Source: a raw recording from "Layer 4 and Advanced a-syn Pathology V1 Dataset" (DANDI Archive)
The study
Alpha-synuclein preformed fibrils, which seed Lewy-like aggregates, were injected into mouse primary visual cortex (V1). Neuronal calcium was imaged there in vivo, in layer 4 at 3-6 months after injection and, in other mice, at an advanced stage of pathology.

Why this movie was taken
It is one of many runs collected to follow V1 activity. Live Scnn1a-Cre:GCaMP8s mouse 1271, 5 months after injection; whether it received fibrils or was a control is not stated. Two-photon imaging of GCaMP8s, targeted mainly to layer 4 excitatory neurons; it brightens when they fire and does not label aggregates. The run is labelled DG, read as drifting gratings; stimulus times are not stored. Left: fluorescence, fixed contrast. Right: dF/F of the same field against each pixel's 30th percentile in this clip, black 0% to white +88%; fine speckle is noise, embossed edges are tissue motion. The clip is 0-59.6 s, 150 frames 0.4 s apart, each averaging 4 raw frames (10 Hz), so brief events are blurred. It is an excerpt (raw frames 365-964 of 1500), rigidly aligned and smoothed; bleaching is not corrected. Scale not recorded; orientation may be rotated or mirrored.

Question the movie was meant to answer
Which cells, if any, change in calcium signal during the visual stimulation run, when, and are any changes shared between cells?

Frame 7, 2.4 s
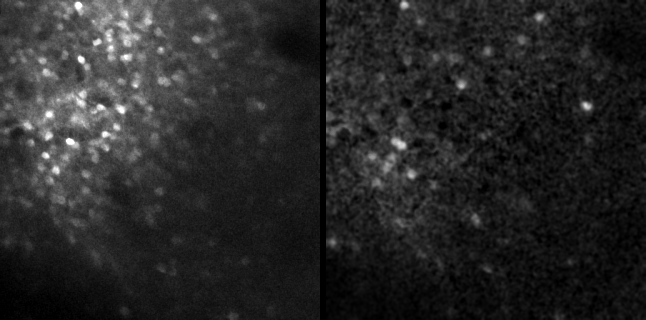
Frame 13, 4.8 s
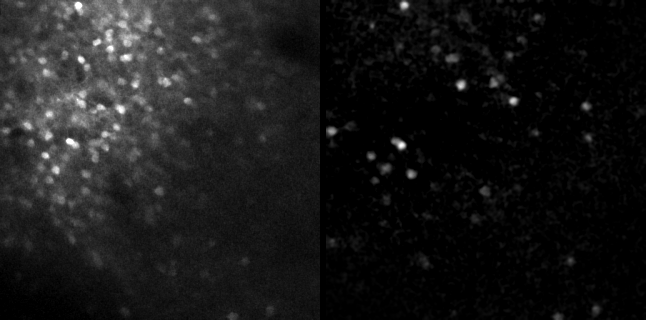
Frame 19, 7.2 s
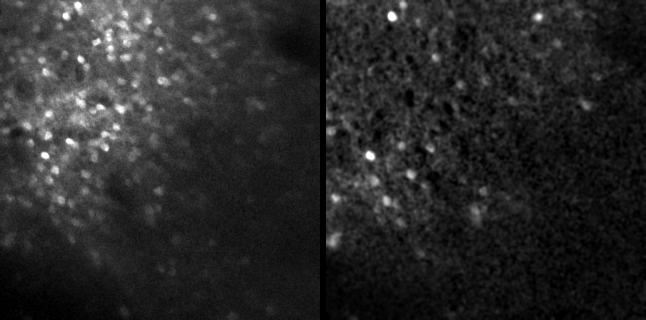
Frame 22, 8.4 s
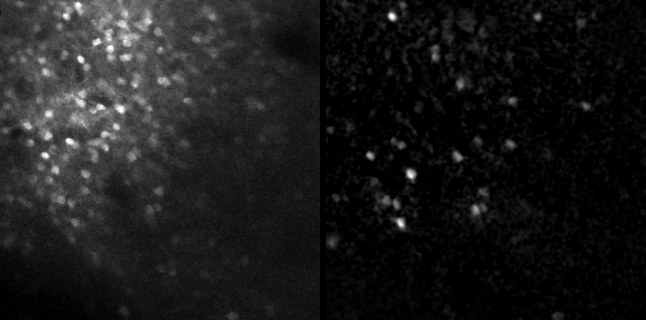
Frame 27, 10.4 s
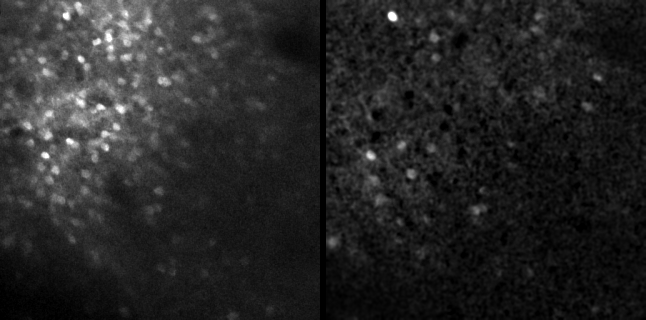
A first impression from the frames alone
Neurons follow a 4 s beat in two phase groups: one with the neuropil rise, one 1.5-2 s later. Frames and notes: the diffuse signal rises repeatedly near 2.0, 6.8, 10.4, 14.0, 18.4, 22.4, 42.4, 46.4, 54.4 and 58.8 s. Some somata peak with it and others stand out as it falls (4.4, 8.0, 12.0, 56.4 s). Inference: the second group could be OFF responders, cells tuned to a later part of a grating cycle, cells released from inhibition, or slow responders. Two phase groups in a population targeted to layer 4 would suggest that the network answers both halves of the stimulus cycle. Stimulus times are missing.

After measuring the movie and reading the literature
Few visual neurons lag a shared 4-second rhythm
In one recording of mouse visual cortex the tissue brightens about every 4 seconds; most cells locked to this rhythm (74 of 82) peak with it, and about 8 of 189 measured cells, 5 of them repeating in a split test, brighten just after it.

Two comparable phase groups are not shown. Once neuropil is subtracted, the lags of locked cells in this run do not reject a single mode (p=0.38 and 0.49), and no stimulus times exist to name a phase as ON or OFF. With no subtraction one mode is rejected (p=0.03), but the late cells are then 5 of 114.

What is plainly there is a beat. The whole field carries a sharp 0.25 Hz line, 62 times its neighbours, with the diffuse signal climbing from about 2.0 to 3.2 s of each cycle. It is the strongest line above 0.1 Hz in three of four other grating runs, weak in one of those three and in the fourth, and missing in the single spontaneous run. A repeating stimulus trial is the natural cause, but inferred. Averaging or excerpting cannot create such a line, although the excerpt gives only 15 cycles.

Between 60 and 82 of 189 somata lock to it after ordinary neuropil correction. Most of them, 51 of 60 and 74 of 82, peak within 0.8 s of the neuropil. The rest form a tail: 8 or 9 cells lag by 0.8-2.8 s, and three by 1.25-2.25 s. The frames named for the late group hold no clear excess of somatic peaks; cells probably stood out because the haze had dropped (inference).

A late minority is nonetheless more than noise in this movie. Jittered cycles give 3 late cells at most after subtraction. On alternate cycles, 5 of 10 selected cells pass a strict repeat test, and all 6 cells chosen in the first half are late in the second. Five of six surrogate periods give no pass, while 4.4 s gives two. The held-out signal stays low as neuropil rises and climbs as it falls, so a slow form of the common response is unlikely. Against this, only 2 cells pass without subtraction, and published work warns that strong correction delays peaks. Late cells are more often in the dim lower field (5 of 8; post hoc), so visual position or depth may matter.

In the other four grating runs 0, 1, 1 and 2 cells pass; the minority is clear in one run of five.

The best reading is ordinary: one common trial response plus a few cells answering its offset or a later part. Mixed ON and OFF cells in mouse V1 are published, as is delayed reactivation after gratings. No source paper was found. The cause is untested, and nothing here bears on synuclein pathology.

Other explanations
(1) Neuropil over-subtraction makes in-phase cells look late. For: the late share of locked cells grows 4%, 10%, 15% with coefficient 0, 0.5, 0.7; with none only 2 distinct cells pass the split test; in run 273 passes are 0, 2, 4. Against: 5 of 114 cells are late with no subtraction, above the jitter null maximum of 4; the held-out unsubtracted trace is also late. Main cause: about 0.2.
(2) Slow response with the same onset. Against: the held-out trace stays low during the neuropil rise. Likely for cells at +0.3-0.7 s; about 0.1 for the late cells.
(3) Motion or focus. For: shifts have a little power at 4 s (0.05 px, 3-5x neighbours) and image sharpness has an 18x line at 4 s, which a diffuse calcium rise would also lower. Against: 7 of 8 late cells survive shift regression; strong blobs are not embossed pairs. Depth motion was not measured (about 0.05).
(4) Monitor light leak for the beat. Against: modulation scales nearly with brightness (1.7 counts at 35, 11.8 at 312); a small leak in dark regions is not excluded (about 0.05).
(5) Display effect: cells stand out when haze falls. Likely explains part of the reader's impression (inference).
(6) Visual-field position or depth: 5 of 8 late against 14 of 74 in-phase cells lie low in the field (p=0.015, post hoc); local neuropil there is 0.15 s late. Not separable here.
(7) Release from inhibition, or pathology: not testable.

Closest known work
Nearest: PMC9072422 (opened in passages): mouse V1 two-photon GCaMP6s; OFF cells 55%, ON 27%, both 18%, in domains; about 25% of data from layer 4. Same: cells of different polarity in V1. Differs: receptive-field kernels, not phase in a grating trial. Left as new: only that about 8 of 189 cells in one run lag the common beat.
PMC4537103 (opened in passages): early and delayed reactivation of mouse V1 after a grating flash, late part about 2 s. Differs: same cells early and late, layer 2/3, flashes.
PMC5519560 (opened in passages): V1 neuropil strongly driven by gratings; too strong a correction delays response peaks. Same: shared beat and artefact risk. Differs: layer 2/3.
PMC7092962 (opened in passages): about 90% of layer 4 cells respond to gratings; no phase analysis in the passages read.
PMC8643497 (opened in passages): fibril-seeded mice, S1 layer 2/3, hyperreactivity; not V1.

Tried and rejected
Against my reading: Silverman unimodality p=0.03 with no subtraction allows more than one mode; mixture BIC prefers two components; second-harmonic R2 of peak events exceeds surrogate periods at 0-0.7 in the main movie (not at 1.0), and in 110 at all coefficients, so 110 may hold two event phases, but motion there is up to 7 px and its late cells fail the split test. Against the late cells: 2 passes of 7 at the 4.4 s surrogate; split-test counts are cell-halves, so 8 passes are 5 cells; in 273 split-half rho is -0.22. Uninformative: onset counts by phase (89 onsets, p=0.19). For: split-half rho 0.41 at 4 s against -0.06 to -0.36 elsewhere; within-cell phase agreement 0.69 against 0.56 shuffled, not corrected for bursts of events.
Processing: 4-frame averaging gives 10 bins a cycle, so lags under about 0.4 s are coarse, but averaging cannot make a 4 s line or move a cell by 1 s; the excerpt holds 15 cycles only; the 12 s high-pass is applied equally to all cells. dF/F panels were not used; frames were linearised from the 8-bit panel (0.1% saturated, no duplicates). The ROI border excluded a bright edge cell (x 232, y 316) that also lags (+1.14 s, coherence 6.0, no subtraction) and is not in any count.

